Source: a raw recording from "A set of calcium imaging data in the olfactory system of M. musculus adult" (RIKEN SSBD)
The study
In vivo two-photon GCaMP imaging of the adult mouse olfactory system, from sensory neurons to mitral/tufted cells, comparing activity during nasal airflow and during odors at several dilutions.

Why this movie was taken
It is one trial of a concentration series with blank, acetophenone-mixture and guaiacol-mixture trials. A tracheotomized mouse gets artificial sniffing (one cycle per 0.6 s, inferred). GCaMP3 reports calcium in olfactory bulb mitral/tufted cells (dendrites in glomeruli, inferred). The odor, a guaiacol mixture at 1:900, is inferred from the file label; proportions are unknown. Stimulus times were not recorded; onset near 55 s is inferred from signal timing in sampled trials, and the end is unknown. Both panels show the same 509 x 24 µm strip, 0.66 µm per pixel. Top: fluorescence (gray). Bottom: dF/F against the 48-53 s mean, blurred by 4 µm: black no change, red +30%, yellow +80%, white +150% or more, blue -25%, cyan -50%. 207 frames, 0.106 s apart, each the mean of 3 scans, cover 48.0-69.8 s of a 73 s recording. No motion or bleaching correction; detector offset not subtracted.

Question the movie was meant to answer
Does calcium along the strip change during the trial, and if so where, when and in which direction?

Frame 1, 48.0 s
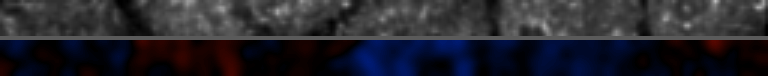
Mitral and tufted cells of the olfactory bulb send apical dendrites into glomeruli, where axons of sensory neurons sharing one odorant receptor release glutamate onto them. Local interneurons shape that drive through inhibition, so an odor can raise calcium in some glomeruli and lower it in others. The strip appears to cross about five GCaMP3-filled territories, each roughly 80-140 µm wide and mottled with fine processes. They are probably glomerular neuropil, and the dark, mostly oblique gaps between them could be glomerular borders or blood vessels.

In this tracheotomized mouse, artificial sniffing draws air through the nose about every 0.6 s. Airflow alone can excite sensory neurons mechanically, as known from other work, so the bulb is not silent before odor. The trial asks how guaiacol mixture, expected near 55 s, changes this ongoing activity.

At 48.0 s the cells are in their baseline state. The central territory sits modestly below its own 48-53 s average and its neighbour on one side slightly above, with the remainder close to average. Because these differences follow territories, they probably reflect glomeruli at different points of sniff-driven or spontaneous activity, though one frame cannot exclude noise or slight tissue movement. None can be an odor response if the inferred onset is right.

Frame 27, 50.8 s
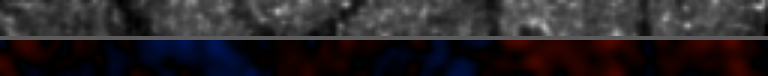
The mitral and tufted cells are still fluctuating around baseline, and the fluctuation is rhythmic and glomerulus-specific. The central territory swings by about 8% either side of its average and peaks near 48.2, 48.8, 49.4, 50.0 and 50.5 s. The neighbour it was compared with earlier does roughly the opposite, its peaks lagging by about 0.3 s.

A repeat every 0.6 s matches the inferred artificial sniff directly, so airflow probably drives sensory neurons each cycle. Sniff-locked activity without odor is well known in these cells and has been attributed partly to mechanosensation in sensory neurons (PMC7378796). Receptor differences and local inhibition could set each glomerulus's preferred phase, and GCaMP3's slow kinetics would blunt these modest swings.

Opposite signs at territory borders, with the tissue staying in register, make noise, movement or a uniform brightness change unlikely. The neighbour's two parts, split by an oblique gap, rise almost together, the part next to the central territory leading by about 0.05 s. They may be two glomeruli of similar phase or one. No territory shows a sustained change.

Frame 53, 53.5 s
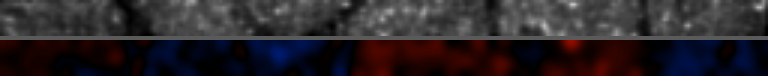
The mitral and tufted cells remain in their airflow-driven rhythm, each presumed glomerulus filling and clearing calcium at its own phase. The central territory rises every 0.6 s, near 51.2, 51.8, 52.3, 53.0 and 53.5 s, and dips below average between these peaks. The far-side territory, on its other flank, follows by less than 0.1 s, while the two-part neighbour peaks about 0.3 s later, close to opposition. The neighbour's halves stay nearly together, and both end territories cycle weakly, by about 3%.

The order of peaks is the same as in the preceding seconds, although the far-side swing varies from cycle to cycle. A fixed order with varying size is what repeated sniffs would give if each glomerulus had a set delay but an unsteady drive. Differing sensory input and local inhibition could set these delays, but calcium alone cannot separate them.

Activity after 53 s falls just outside the baseline window yet stays within the same modest range, so there is still no sign of an odor response.

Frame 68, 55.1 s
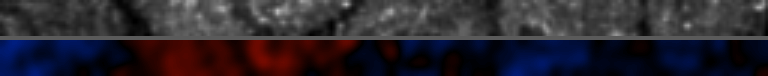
The mitral and tufted cells are still following airflow, and the odor has not yet visibly changed their activity. Dendrites in the two-part neighbour are above average near 53.9, 54.5 and 55.1 s and fall between, while the far-side territory peaks near 53.7, 54.3 and 54.9 s, in near opposition. These highs recur every 0.6 s, at the same phases as in the preceding seconds. The neighbour's halves keep nearly the same phase, so timing does not yet separate them clearly.

One small patch of the central territory, beside the neighbour, averages about 8% above its earlier level while its surroundings average zero. It still rises and falls with them, so it is probably more strongly driven dendrites, not a process with a separate rhythm.

Both end territories average only 2-3% below their baseline and go on cycling. Slow drift or a spontaneous decline could explain so small a change, and it precedes the inferred odor onset. The neighbour's 55.1 s rise is no larger than its usual beat, so it cannot be called an odor response.

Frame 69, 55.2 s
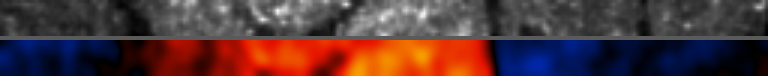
Mitral and tufted cells in the central territory have abruptly broken out of their baseline rhythm. Within one 0.1 s frame their calcium signal goes from near average to about +45%, across almost the whole territory, with its fine processes brightening in place. The adjoining half of the two-part neighbour climbs from +7% to about +35%, while its other half reaches only about +15%, the first clear sign that they are separate glomeruli.

This exceeds every earlier swing and matches the inferred odor onset, so it is probably the first guaiacol-mixture response. The rise begins about 0.2 s before this territory's next airflow peak was due. The acetophenone trials of the series begin at the same point in the sniff, as expected if odor enters with an inhalation. Sensory neurons whose receptors bind the mixture would fire together, releasing enough glutamate to depolarize the dendrites and admit calcium through NMDA receptors and voltage-gated channels.

The rise stops sharply at the gap bordering the far-side territory, which argues against a general brightness change. That territory has fallen to about -11%, slightly below any earlier trough, so its dip may be odor-evoked. The end territories, at about -5%, are not yet distinguishable from their usual lows.

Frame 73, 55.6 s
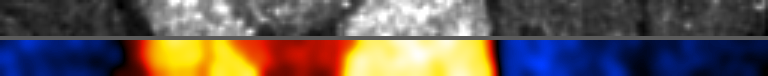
Mitral and tufted cells now respond glomerulus by glomerulus, in sequence. The central territory keeps filling with calcium, passing +80% by 55.3 s and reaching about +125% by 55.6 s, with its climb slowing. The outer half of the two-part neighbour starts roughly 0.1 s after it and peaks near +80% at 55.5-55.6 s. In the series' blank trial these two glomeruli also rise, but only a quarter to a third as far, so airflow switching or trace odor could account for a minor part.

The half between them reaches about +45% at 55.3-55.4 s and falls to about +20% at 55.6 s while both flanks stay high. This strongly supports separate glomeruli. Its brief rise could be an odor-boosted sniff transient, or excitation cut short by local inhibition.

The far-side territory sinks to about -19%, and both end territories slide to -7 to -10%. Their next airflow pulse, due near 55.4-55.6 s, does not appear. This suppression begins with the odor response and is absent from the blank, so it is probably odor-evoked. Lateral inhibition is possible, but glutamate imaging in other mice found such dips nearly always mirrored by reduced glutamate release (PMC8059884), so loss of sensory drive is at least as likely.

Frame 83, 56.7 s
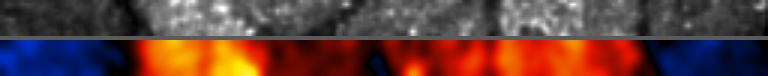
The odor response has shifted between glomeruli. Central mitral and tufted dendrites empty of calcium without rebounding, from about +120% at 55.6-55.8 s to about +17% by 56.7 s, with one small spot still much higher. Weakening sensory input, through adaptation or presynaptic inhibition, or local inhibition of the dendrites could produce this; odor offset cannot explain it alone, since another glomerulus is just being recruited.

That glomerulus is the far-side territory: it recovers from its dip at 55.9-56.0 s, rises slightly at 56.1 s, relaxes, then jumps to about +40% at 56.7 s. Odor accumulating at lower-affinity receptors, or release from inhibition, could delay it. Its recovery begins while the central territory is still near +90%, which weakens simple inhibition by that neighbour.

The two-part neighbour's halves, nearly in step before odor, now alternate on the sniff rhythm, the outer half peaking near 55.6, 56.3 and 56.8 s when the inner is lowest. The inner half's earlier fall was therefore probably part of this cycle, not excitation cut short. Both end territories stay 7-10% low and have lost nearly all of their sniff rhythm, which persists in the blank trial, so airflow-driven activity there is probably suppressed by the odor.

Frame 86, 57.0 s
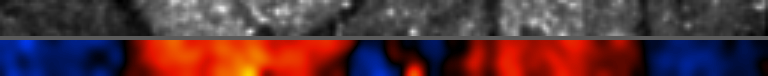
Mitral and tufted dendrites of the two-part neighbour keep trading calcium within the sniff cycle. The outer half holds near +60% until 56.8 s, then clears to about +40% by 57.0 s. The inner half bottoms out just above baseline at 56.8 s, then jumps within one frame from about +15% at 56.9 s to +30% at 57.0 s. This keeps its opposite phase, so each airflow cycle probably still delivers a timed burst of sensory input, with receptor kinetics or local inhibition setting the offset.

The central territory returns on average to its pre-odor level, ending its large response, and about half of it slips slightly below. That could be inhibition, adapted input or an ordinary sniff trough; one cycle cannot say. Its small spot stays near +40-50% at its centre, supporting a process with its own drive or slower clearance.

The late far-side responder falls from about +45% at 56.8 s to +25%, so its rise was a pulse, not the start of a steady plateau. Both end territories remain 8-10% low without a clear sniff rhythm.

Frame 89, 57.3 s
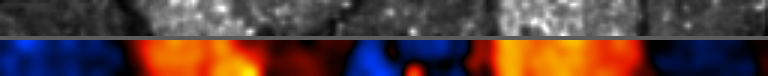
Mitral and tufted dendrites in two separated glomeruli are loading calcium on the next sniff. The far-side late responder holds at about +25-35% until 57.1 s, then climbs to +45-55% at 57.2 s and about +60-65% at 57.3 s. Its rises at 56.1, 56.7 and 57.3 s match the inferred 0.6 s cycle and have grown, so its odor response is probably building sniff by sniff as odor accumulates at its receptors or inhibition eases. GCaMP3 calcium that has not fully cleared could add to this.

The outer half of the two-part neighbour clears to about +25-30% at 57.1-57.2 s, then jumps to +55-65% one frame after the far-side territory. The inner half falls from about +35% to near baseline, keeping its opposite phase, probably through different input timing or local inhibition.

Most of the central territory stays slightly below its average, with its small spot still raised. It has not joined this rise, so reduced drive or inhibition is possible, though less than a full cycle has passed. Both end territories remain low.

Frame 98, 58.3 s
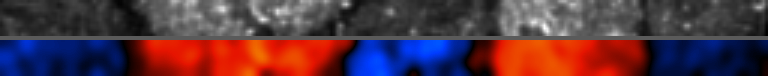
Mitral and tufted dendrites have settled into a split response: some glomeruli pulse with each sniff while the central one stays suppressed. The far-side territory clears to about +35-40% at 57.6 s, then refills to about +75% at 57.9 s, its highest peak so far and about 0.6 s after the last. This supports a sniff-by-sniff build-up, though residual GCaMP3 calcium may contribute. One flank rises much less but in step, so this territory may have unevenly driven dendrites or adjoin another glomerulus.

The two-part neighbour's outer half troughs at 57.7 s and peaks by 58.0 s, when the inner half is near baseline. The inner half is high at 57.6 and again at 58.2-58.3 s, so opposite phase persists.

Most of the central territory has stayed below average through about two cycles, sinking smoothly to about -17%, with patches near -28%. Its sniff pulses are almost gone, so this is not an ordinary sniff trough. Local inhibition or adapted sensory input could explain it. Its small spot fades after 57.7 s and is slightly below baseline by 58.2 s, perhaps as separate drive ends. Both end territories remain low, the opposite one without measurable rhythm.

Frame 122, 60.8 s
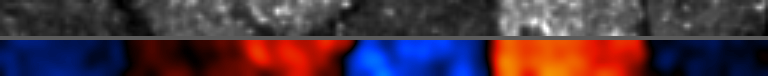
Mitral and tufted dendrites now hold the split response, with calcium still cycling in the glomeruli beside a silenced central one. The central territory settles at about -20%, with its deepest patches near -30%, its near-baseline patches fill in, and its pre-odor rhythm is no longer measurable. Sustained inhibition or adapted sensory input has probably removed its airflow-driven activity; bleaching fits poorly beside glomeruli that keep refilling.

The far-side territory pulses on every sniff between about +35-40% and a peak that slips from near +70% at 58.6 s to +62% at 60.4 s. Its build-up has therefore ended and turned into a slow decline.

The outer half weakens faster, its peaks falling from about +45% at 58.6 s to +32% at 60.5 s and its troughs to about +5%, suggesting adaptation. The inner half does the reverse: its peaks grow slightly to about +41%, in near opposition, so adaptation is not uniform. The two halves keep separate sniff phases although they were almost in step before odor, so the odor has probably changed the timing of drive or inhibition in at least one. The end territory beside the far-side one edges toward baseline with a faint shared rhythm; the opposite end stays near -10% and silent.

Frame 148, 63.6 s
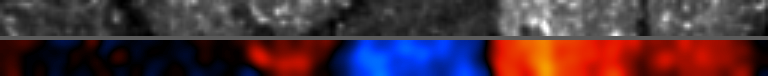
Mitral and tufted dendrites switch activity together in several glomeruli from about 61.2 s, around a central glomerulus that stays silenced near -23%. The opposite end climbs from -10% to about baseline within 0.3 s and regains its sniff rhythm. The end beside the far-side territory leaves its long low by 61.7 s and pulses to about +20-25% by 63.5 s. The far-side pulse, which had slipped to +55%, jumps back to about +73% at 61.6 s.

The inner half peaks near +36% at 61.2 s, then sinks to about -15% at 62.3-62.8 s, its lowest level so far. It misses about two sniffs before pulsing weakly again at 63.1 s and rising to about +16% at 63.6 s. The outer half also sinks, to about -10%.

The stimulus end was not recorded, but these changes come about 6 s after the response began. The acetophenone trials show the same inner collapse and end recovery at nearly the same time, and in the blank the central glomerulus rises again near 61.5 s. The odor or its airflow switch therefore probably ended near 61 s. Easing suppression would free the ends, while loss of drive or an off-inhibition would silence the inner half. Central silence outlasting this moment favours a slow after-effect.

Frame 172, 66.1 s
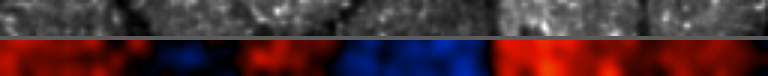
Mitral and tufted dendrites in the central glomerulus are beginning to escape their long silence. Their calcium stays near -22% through 65.4 s, shows a faint rise at 65.6 s and reaches about -10% by 66.1 s as fine processes reappear. These two rises fall about one sniff apart, so airflow is probably starting to drive the dendrites again, through returning sensory input or partial relief from inhibition. The silence has outlasted the probable stimulus end near 61 s by more than four seconds, so inhibition driven directly by ongoing odor input is unlikely to be its only cause; slow sensory recovery, lingering odor or a lasting circuit change could sustain it.

The other glomeruli still follow airflow on every cycle. The far-side territory peaks near +60% at 64.0, 64.6 and 65.2 s, then weakens slightly, while its adjoining end grows from about +24% to +32% by 65.2 s, making optical spillover alone unlikely. The opposite end, already cycling again, peaks near +10-13% once per sniff, opposite to the outer half. The inner half pulses to about +20%, so its earlier suppression was temporary.

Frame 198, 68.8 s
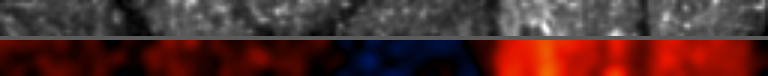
Mitral and tufted dendrites in the central glomerulus regain their airflow rhythm, sniff by sniff, as their long suppression lifts. Their calcium now pulses every 0.6 s. Its peaks climb from about -9% at 66.1 s to -2%, +3%, +7% and, at 68.5 s, +17%, while its troughs rise in step from about -17% at 66.5 s to near baseline at 68.8 s. Pulse size and resting level therefore recover together. Recovering sensory input fits both; easing inhibition or lingering calcium between pulses could contribute.

The central highs again precede the outer half's by about 0.3 s, as before odor, so these two have kept or regained their original order. The inner half, shifted later during the odor, is moving back toward the outer half's phase, which suggests that whatever changed its timing is fading too.

The far-side territory still pulses between about +20% and +40%, its adjoining end peaking near +22% about 0.05 s later. This elevation long after the probable stimulus end means recovery is uneven; lingering odor, prolonged sensory firing or local excitation could sustain it. The opposite end now peaks near +20%, above its pre-odor level, so it too may be overshooting after suppression.

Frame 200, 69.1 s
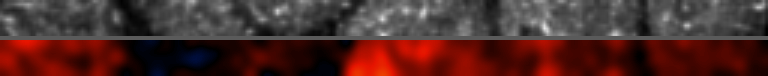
Mitral and tufted dendrites in the central glomerulus now fire a strong sniff-timed pulse, the clearest sign yet that its long suppression has lifted. Their calcium climbs from just below baseline at 68.8 s to near baseline at 69.0 s, then jumps to about +20% by 69.1 s, with fine processes brightening in place. This high comes one sniff after the +17% pulse at 68.5 s and exceeds it, so recovery is still growing. Returning sensory input or easing inhibition could explain it, perhaps with some rebound excitation. The rise is strongest beside the inner half, so dendrites within this glomerulus may recover unevenly.

The far-side territory and its adjoining end clear together, to about +10-15%, as the central one fills. The opposite end rises to about +15% while the outer half falls back to baseline, preserving their opposition. Such exchange between glomeruli fits differently timed airflow drive rather than continuing odor input.

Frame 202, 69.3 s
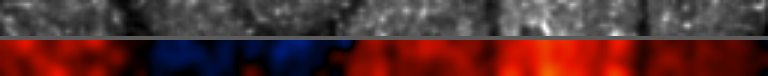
Mitral and tufted dendrites in the far-side territory take their turn in the sniff cycle as the central glomerulus begins to clear. Central calcium peaks at about +25% at 69.2 s, then eases to about +17%, while far-side calcium starts rising at 69.2 s and jumps to about +33% by 69.3 s. The far-side high comes about one inferred sniff after its 68.7-68.8 s one, and the central glomerulus leads it by roughly 0.2 s. Different sensory input timing or local inhibition could set that order. Before odor the lead was under 0.1 s, so this pair's timing has not fully returned.

This far-side pulse is about half its odor-period peaks, so its activity is still fading. Its adjoining end dips and begins to recover, to about +11%, slightly behind it, as on earlier cycles. Such a lag makes spillover alone an unlikely source of its signal.

Both halves of the two-part neighbour sink to about -5%, sharing a low. They also shared lows before odor, so this looks like a return toward their original timing. The opposite end stays near +17%.

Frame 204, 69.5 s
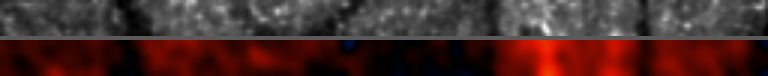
Mitral and tufted dendrites pass the sniff-timed activity on to the two-part neighbour as the central glomerulus clears. The outer half's calcium jumps from about -5% to +10% in one frame at 69.4 s, and most of the inner half follows by 69.5 s, reaching about +8%. A rise this quick points to fresh calcium entry, probably from a new burst of sensory input, perhaps helped by release from inhibition. The halves now rise about 0.1 s apart after sharing a low, so their odor-period opposition has loosened. Before odor the inner half led slightly; now it lags, so its original timing is not fully restored.

Central calcium falls from about +17% to near baseline within 0.2 s, so its latest rise was a pulse rather than a sustained rebound. The far-side territory stays high through 69.4 s, then eases to about +23%, its brightest processes holding longest. Its adjoining end peaks with it at about +15% and begins to fall.

The opposite end sinks to about +7% as the outer half fills, keeping their opposition. This orderly exchange fits airflow drive, with the far-side territory still somewhat elevated.

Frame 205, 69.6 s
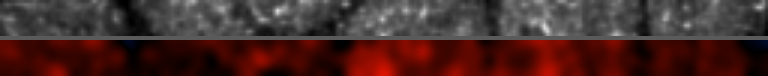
Mitral and tufted dendrites in the central glomerulus fire again, right on the next inferred sniff. Their calcium jumps from near baseline to about +14% within one frame, as fine processes brighten in place. This keeps the once-per-sniff rhythm that has been growing since about 66 s. The flank beside the inner half is again strongest, which suggests consistently uneven drive or recovery among its dendrites. Renewed sensory input is the likely trigger, with easing inhibition perhaps allowing it through.

The far-side territory clears to about +14% and its adjoining end to about +7%, repeating their exchange with the central glomerulus at 69.1 s. The outer half drops from +11% to about +5%, so its rise was a brief pulse, while a patch near the middle of the two-part neighbour stays near +15-20%. The opposite end changes little. Because each change recurs at the same point in the cycle, airflow is sufficient to explain it without new odor.

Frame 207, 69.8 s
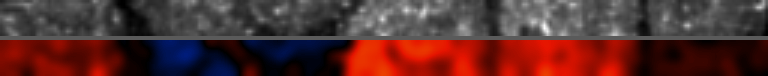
Mitral and tufted dendrites repeat the whole sniff-timed sequence, with the central glomerulus now firing its strongest pulse since its odor response ended. Its calcium climbs from about +14% to +35% within one frame, again most strongly beside the inner half, then eases slightly. This exceeds the previous pulse, near +25%, and the pre-odor peaks, near +10%. Recovery has probably passed into mild overshoot, perhaps through rebound excitation or renewed sensory drive.

The far-side territory rises to about +26% one frame later, while both halves of the two-part neighbour sink together to about -5% and the opposite end holds near +15%. The same arrangement appeared at 69.2-69.3 s, one inferred sniff earlier, supporting a stable airflow-locked order, including the halves' shared low.

Over the recording, then, the presumed glomeruli were excited briefly, excited repeatedly or suppressed at different times, and several changed again together near 61 s, probably when the stimulus ended. Changing sensory input probably contributes throughout, with local inhibition possible; the adjoining end stays just above baseline.

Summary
Sensory axons sharing one odorant receptor excite mitral and tufted dendrites within a glomerulus, while local interneurons shape that drive. Here GCaMP3 calcium in about six presumed glomeruli first cycled modestly every 0.6 s (48-55.1 s), each at its own phase, probably because artificial sniffing excites sensory neurons. At 55.2 s, near the inferred odor onset, calcium surged in the central glomerulus, reaching about +125% at 55.6 s. The outer half of the two-part neighbour followed about 0.1 s later, reaching about +80%. Both end territories fell by about 10% and nearly lost their sniff rhythm.

The central glomerulus then emptied and stayed silent near -20 to -24% from about 59 to 65 s. The far-side glomerulus first dipped, then built up over successive pulses to about +75% at 57.9 s and kept cycling. The neighbour's halves pulsed in near opposition, the outer weakening. Around 61.2 s several glomeruli switched together: the ends regained their rhythm, the inner half collapsed and the far-side pulse grew again. From 66 s the central pulses returned, each larger than the last, reaching about +35% just before 69.8 s.

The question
Yes, calcium changes along the strip, and the movie clearly shows where, when and in which direction. The central glomerulus and outer half rise abruptly (55.2-55.6 s), the far-side one rises from about 56.1 s, and the ends fall. By 58.3 s the central glomerulus is below baseline as its neighbours on both sides are raised. At 69.1 and 69.8 s it is above baseline again. Opposite changes side by side rule out uniform bleaching or brightness change as the main cause, and the tissue does not shift.

In the series' blank trial the central glomerulus and outer half also rise, but only to about +30%, without the suppression, the inner and far-side responses or the silencing of the ends. Most of the response therefore needs odor, with a minor part from airflow switching or trace odor. The acetophenone trials give a similar central surge and silence, so these are not specific to guaiacol. Stimulus times are unrecorded, but shared changes across the series suggest an end near 61 s.

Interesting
1. The central glomerulus switches from strong excitation to silence that outlasts the probable stimulus by more than four seconds, then recovers sniff by sniff and mildly overshoots. Lateral inhibition is possible, but calcium dips in these cells usually accompany reduced glutamate release (PMC8059884), and after longer odor exposure habituation was traced to the sensory neurons (PMC4585128). The sequence is clear; its mechanism is uncertain. Imaging glutamate or sensory terminals alongside these dendrites, with GABA receptors blocked locally, would help.

2. The two-part neighbour's halves are nearly in step before odor (about 0.05 s apart), about 0.2 s apart, with the order reversed, during it, and drift back toward sharing lows by 69.3 and 69.8 s. Odor therefore shifts sniff phase separately in each glomerulus; confidence is fairly high for the shift, low for its cause. Recorded airflow and faster imaging would test whether the change lies in sensory input.

3. The far-side response starts late, grows pulse by pulse and persists. In the acetophenone trials it is larger at higher concentration, which fits lower receptor affinity; slow odor accumulation or easing inhibition also remain possible, and residual GCaMP3 calcium may exaggerate the growth. Confidence is moderate. Measuring odor concentration at the nose while varying sniff rate would test it.

